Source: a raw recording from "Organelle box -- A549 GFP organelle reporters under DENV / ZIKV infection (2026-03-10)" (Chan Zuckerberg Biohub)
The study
Live A549 human lung adenocarcinoma cells, each well carrying one GFP-tagged organelle marker (NPM1, H2BC21, ACTB, SLC3A2 or G3BP1), were imaged in 3D every 6 h on a spinning-disk confocal in two uninfected wells, a Dengue-virus well and a Zika-virus well. The collection allows organelles and cell appearance to be compared across conditions over time.

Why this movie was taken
It is one field of uninfected control well A2, one of 31 control fields with this marker (wells A2 and B2). Nobody chose it for what it shows, so it may be uneventful. Left panel: GFP-tagged H2BC21, marking chromatin, as a maximum projection that may not span the cells' whole depth; gamma 0.7, fixed contrast, and the brightest parts can saturate. Right panel: the same field in label-free phase, reconstructed from brightfield, one plane. Scale 0.353 µm per pixel. Only 4 frames, at 0, 6, 12 and 18 h after the first; cells can move, divide or detach unseen between them. No virus was added to this well; in the infected wells filming began a few hours after virus addition. No correction for bleaching, drift or focus was added.

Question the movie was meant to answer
Without virus, what do the chromatin and the cells look like at each time point, and what, if anything, changes over 18 h, as a baseline for the infected wells?

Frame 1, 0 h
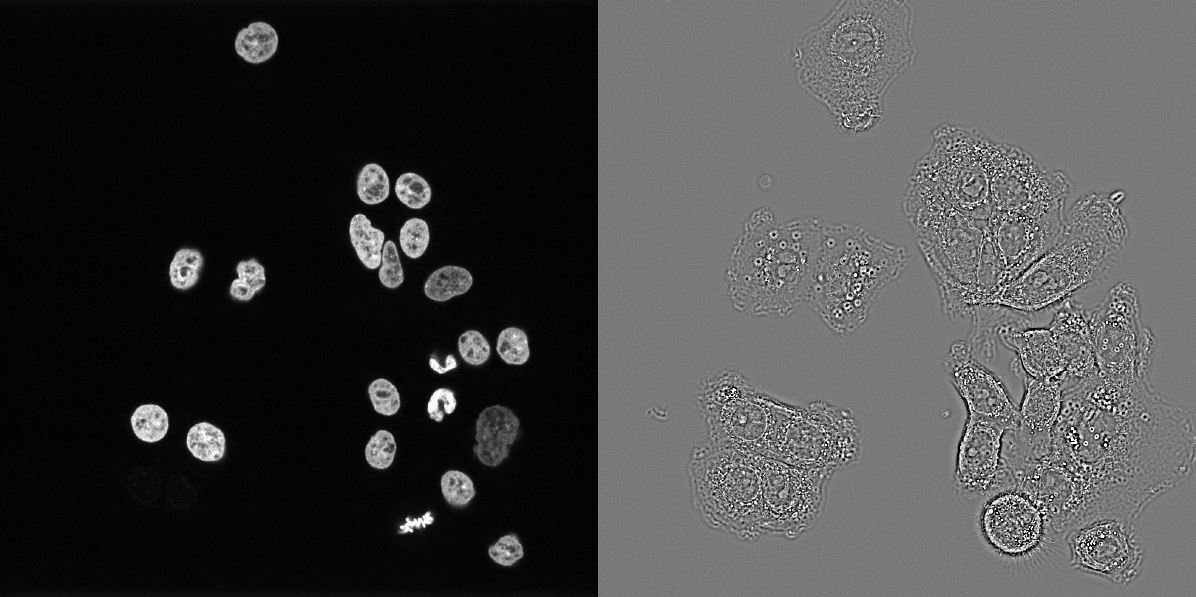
These A549 cells grow as small epithelial islands with open substrate between them, and their GFP-tagged H2B is built into nucleosomes, so its signal reports how much tagged histone is present and how tightly chromatin is packed. In interphase, chromatin fills the nucleus around nucleoli, which exclude it and appear as dark holes; at mitosis it condenses, segregates and decondenses again. This virus-free well asks how much nuclear shape, division and cell loss vary on their own, as the baseline for Dengue and Zika.

The population is proliferating now. Most nuclei are smooth ovals with clear nucleolar gaps and fine brighter foci. One cell has rounded up, with retraction fibres still gripping the substrate, and its chromosomes form a ragged bright bar, probably a prometaphase or metaphase plate seen edge-on. Nearby, two compact, curved, bright chromatin masses are probably sisters in telophase or very early G1, although one time point cannot prove kinship.

The cells are also heterogeneous before any challenge. Two neighbours with large vesicles or droplets have indented or lobed nuclei, and a broadly spread cell has a large, dim nucleus, perhaps polyploid or poorly expressing. Two cells in the lower-left island have barely detectable H2B, probably from low tag expression, since phase shows them intact.

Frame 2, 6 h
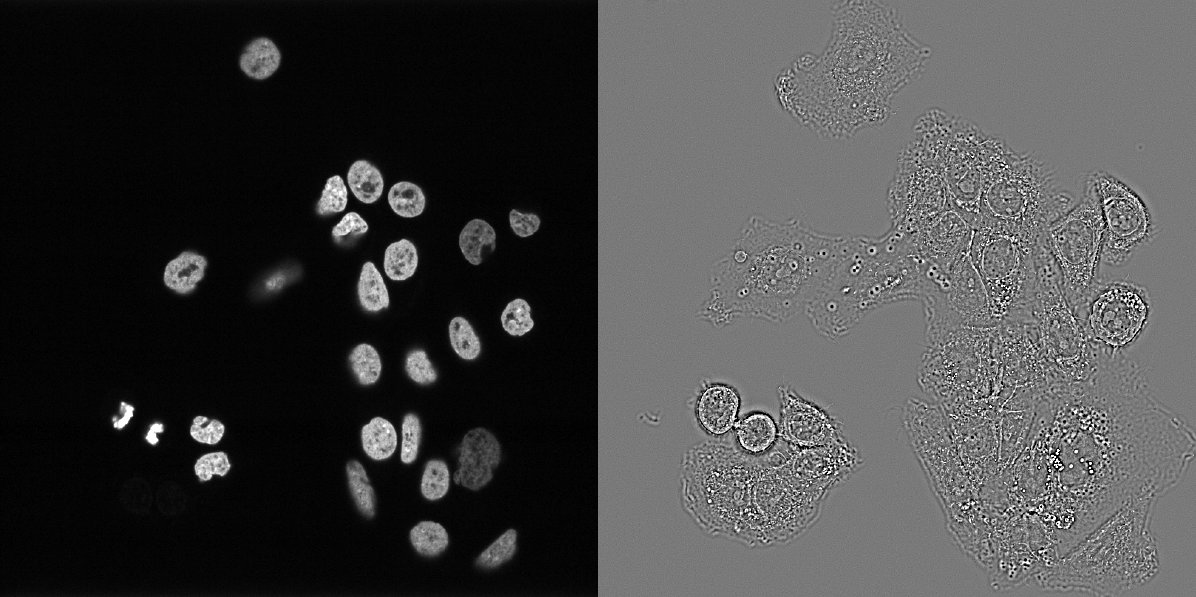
The population has kept dividing: I count about 28 nuclei, up from 23, and no clear cell loss. In the lower-left island, the two H2B-bright cells have become four. One pair of rounded cells, already pinched apart but still joined, holds two compact chromatin masses, probably in telophase; beside them, two small, notched nuclei with nucleolar gaps are probably sisters in early G1. The two barely labelled neighbours remain intact and dim, supporting low expression.

The earlier plate and telophase-like masses are gone, and the nuclear count there fits completed mitosis and decondensation, though migration prevents certain pairing. In the upper main island, two small irregular nuclei have replaced one large lobed nucleus, probably another division: together they carry about as much H2B signal as it did. Two dim nuclei at the upper right probably descend from the dim oval one, keeping its low expression.

A cell at the right edge has also rounded up, but its single nucleus keeps nucleolar gaps, so this is probably retraction of an interphase cell, not mitosis.

One vesicle-rich cell has spread to touch the main island. Its H2B looks blurred, more likely nuclear displacement out of focus than chromatin loss. The large dim nucleus persists with a small marginal bud, so such irregularity occurs without virus.

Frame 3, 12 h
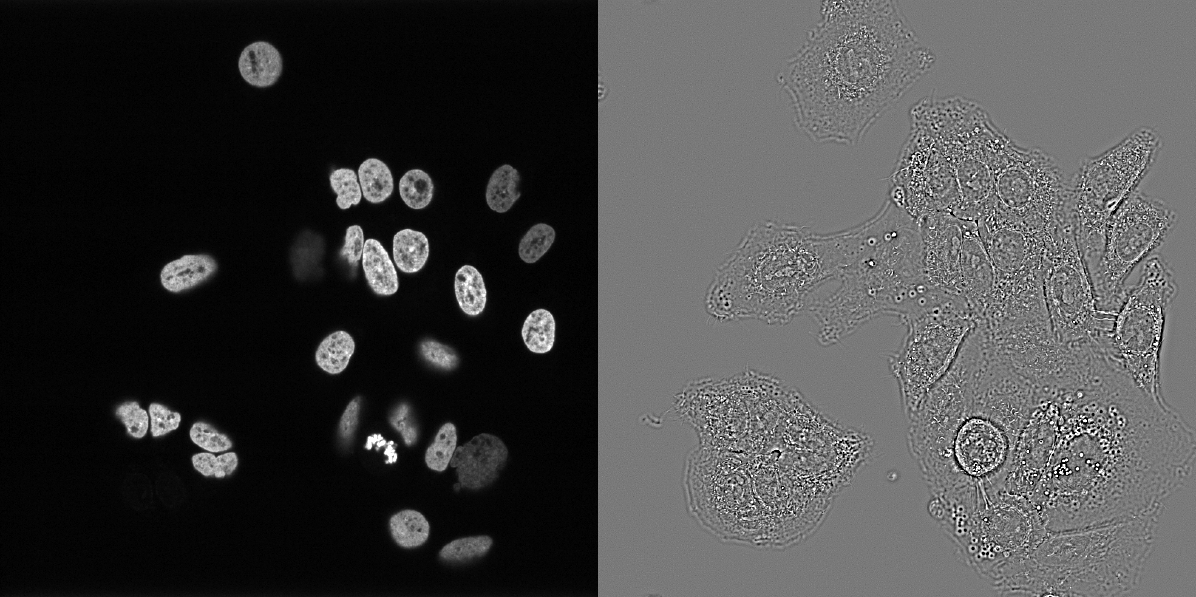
The population has paused in number while its nuclei grow: I again count about 28, with no clear cell loss, so no new division appears completed since the pair already in telophase. In the lower-left island, that pair's compact chromatin masses have become notched interphase nuclei with nucleolar gaps, and the rounded cells have flattened into a smooth-edged island. This supports the late-mitosis reading. The two barely labelled cells persist.

At the right edge, the cell that was round at 6 h has spread, and its small lobed nucleus is now a larger, smoother oval. That nucleus was already interphase and has no evident sister, so respreading and interphase growth explain this better than G1 recovery. The smaller of its dim neighbours has enlarged and smoothed, as expected of a recent daughter. The isolated upper cell and its left-hand counterpart also have larger nuclei, probably from growth through interphase and flattening.

One new cell has rounded up in the lower main island. Its very bright chromosomes form a clumped arc, probably prometaphase, and it likely came from the round nucleus there at 6 h.

The vesicle-rich cell stays attached while its nuclear signal is dimmer and featureless, still best explained by defocus. The large dim nucleus remains undivided, with marginal buds and perhaps a micronucleus.

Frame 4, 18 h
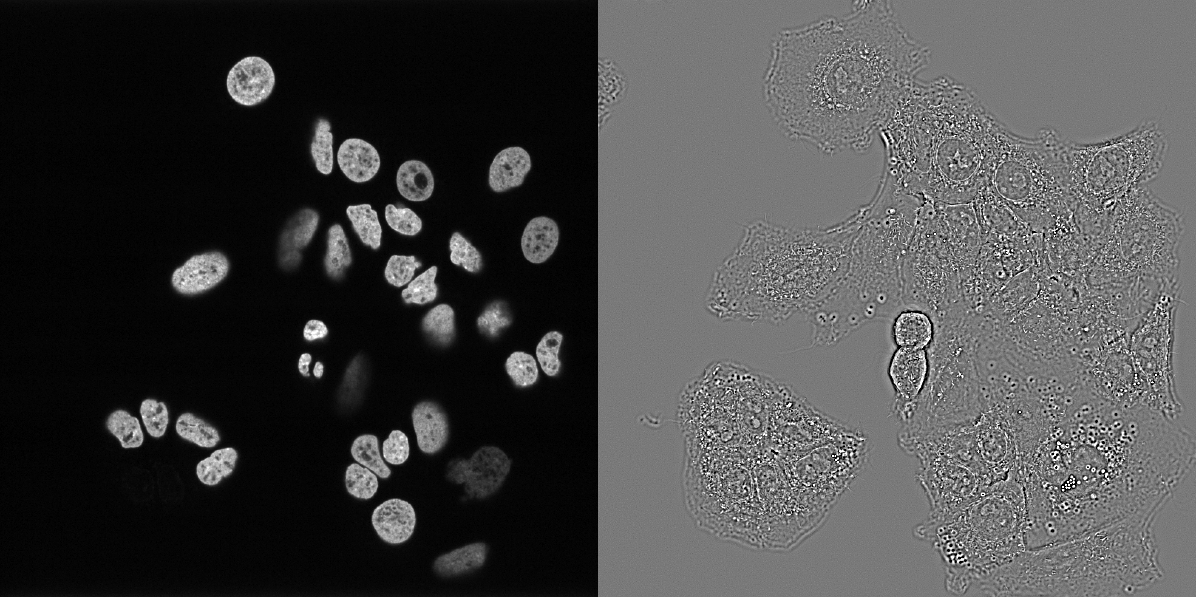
Several more cells have divided across the main island: I count about 34 nuclei, up from 28, with no clear cell loss. The prometaphase-like arc is gone, and three compact nuclei with nucleolar gaps lie nearby; two are probably its daughters, but their pairing is uncertain. At the right edge, two adjacent nuclei of about 137 µm² stand where the once-rounded cell had a single one of 175 µm², so that cell probably divided too. In the island's centre, smaller or angular nuclei have replaced larger ovals, probably recent G1 daughters not yet smoothed.

One rounded pair has probably just divided where a large oval nucleus sat at 12 h. Their chromatin is bright but already has darker gaps, suggesting telophase to early G1. One daughter holds two separate masses, together carrying about three-quarters of the sister's signal, from either missegregation or a lobed nucleus joined outside the imaged depth; early apoptosis is less likely given its paired, intact-looking sister.

Spreading and growth have closed gaps, and the upper isolated cell, its nucleus enlarged further without dividing, now touches the island. The vesicle-rich cell's nucleus has partly reappeared, supporting displacement in depth. The large dim nucleus remains undivided, but its bud is now a broad, faint lobe. The uninfected baseline therefore includes asynchronous mitosis, transient rounding and irregular nuclei.

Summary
These A549 cells cycle asynchronously: chromatin fills interphase nuclei around nucleoli, condenses as a cell rounds up for mitosis, and decondenses as the daughters respread. H2B-GFP follows the chromatin and phase shows the cell bodies. At 0 h one rounded cell held a plate-like bar, and two compact masses were probably finishing division. By 6 h these were gone, nuclei had risen from about 23 to 28, and two bright cells in the lower-left island had become four, one pair still condensed. At 12 h the count was unchanged, and that pair had flattened around notched interphase nuclei while another cell entered mitosis. By 18 h I count about 34 nuclei, including a rounded, recently divided pair. Three other uninfected fields gained nuclei between 6 and 12 h, so the pause here is probably local chance, not a shared rhythm; migration could also alter counts. Meanwhile the islands spread and joined, some undivided nuclei enlarged, and the large dim nucleus and two barely labelled cells apparently stayed undivided.

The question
The movie answers it partly. Without virus, most nuclei at every time are smooth or slightly notched, with nucleolar gaps and fine foci, in flat, attached cells. The changes over 18 h are more nuclei, growth of some interphase nuclei, closing gaps, and transient rounding, usually with condensed or recently condensed chromatin (0, 6, 12 and 18 h) but once around an interphase nucleus (6 h). No widespread chromatin collapse or clear cell death appears. Irregular, dim, lobed or compact nuclei also occur here, so they cannot alone signify Dengue or Zika infection. Some dim or blurred nuclei at 6, 12 and 18 h probably reflect depth; one partly reappeared at 18 h. One field at four times cannot give reliable division or death rates, and no infected well is shown for comparison.

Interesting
1. The large dim nucleus keeps an area near 245-250 µm² for 18 h without visible division, while its bud widens into a lobe and its H2B signal per area falls by nearly half. Prominent perinuclear vesicles persist, without a steady increase. It could be polyploid or senescent; in other epithelial cells, nuclear size and lysosome content rise with time out of the cell cycle [PMC10374620]. Size and persistence are clear, the cause is uncertain, and depth or bleaching could explain the dimming. DNA-content staining, p21, EdU and lipid or lysosome dyes would test this.

2. In the lower-left island, both H2B-bright cells had divided or were finishing division at 6 h, whereas their two barely labelled neighbours stayed two throughout. The bright cells may be sisters cycling together, and the dim pair a slow or silenced lineage. The contrast is clear, but four cells cannot link expression to cycling. Frequent imaging with a DNA dye and a cell-cycle reporter could.

3. At 18 h one daughter of the rounded pair has two chromatin masses, together carrying about three-quarters of the sister's projected signal. Missegregation could produce this, as could a lobed nucleus joined outside the imaged depth; confidence is low. The original z-stack, faster imaging, and kinetochore and lamin labels would distinguish them.

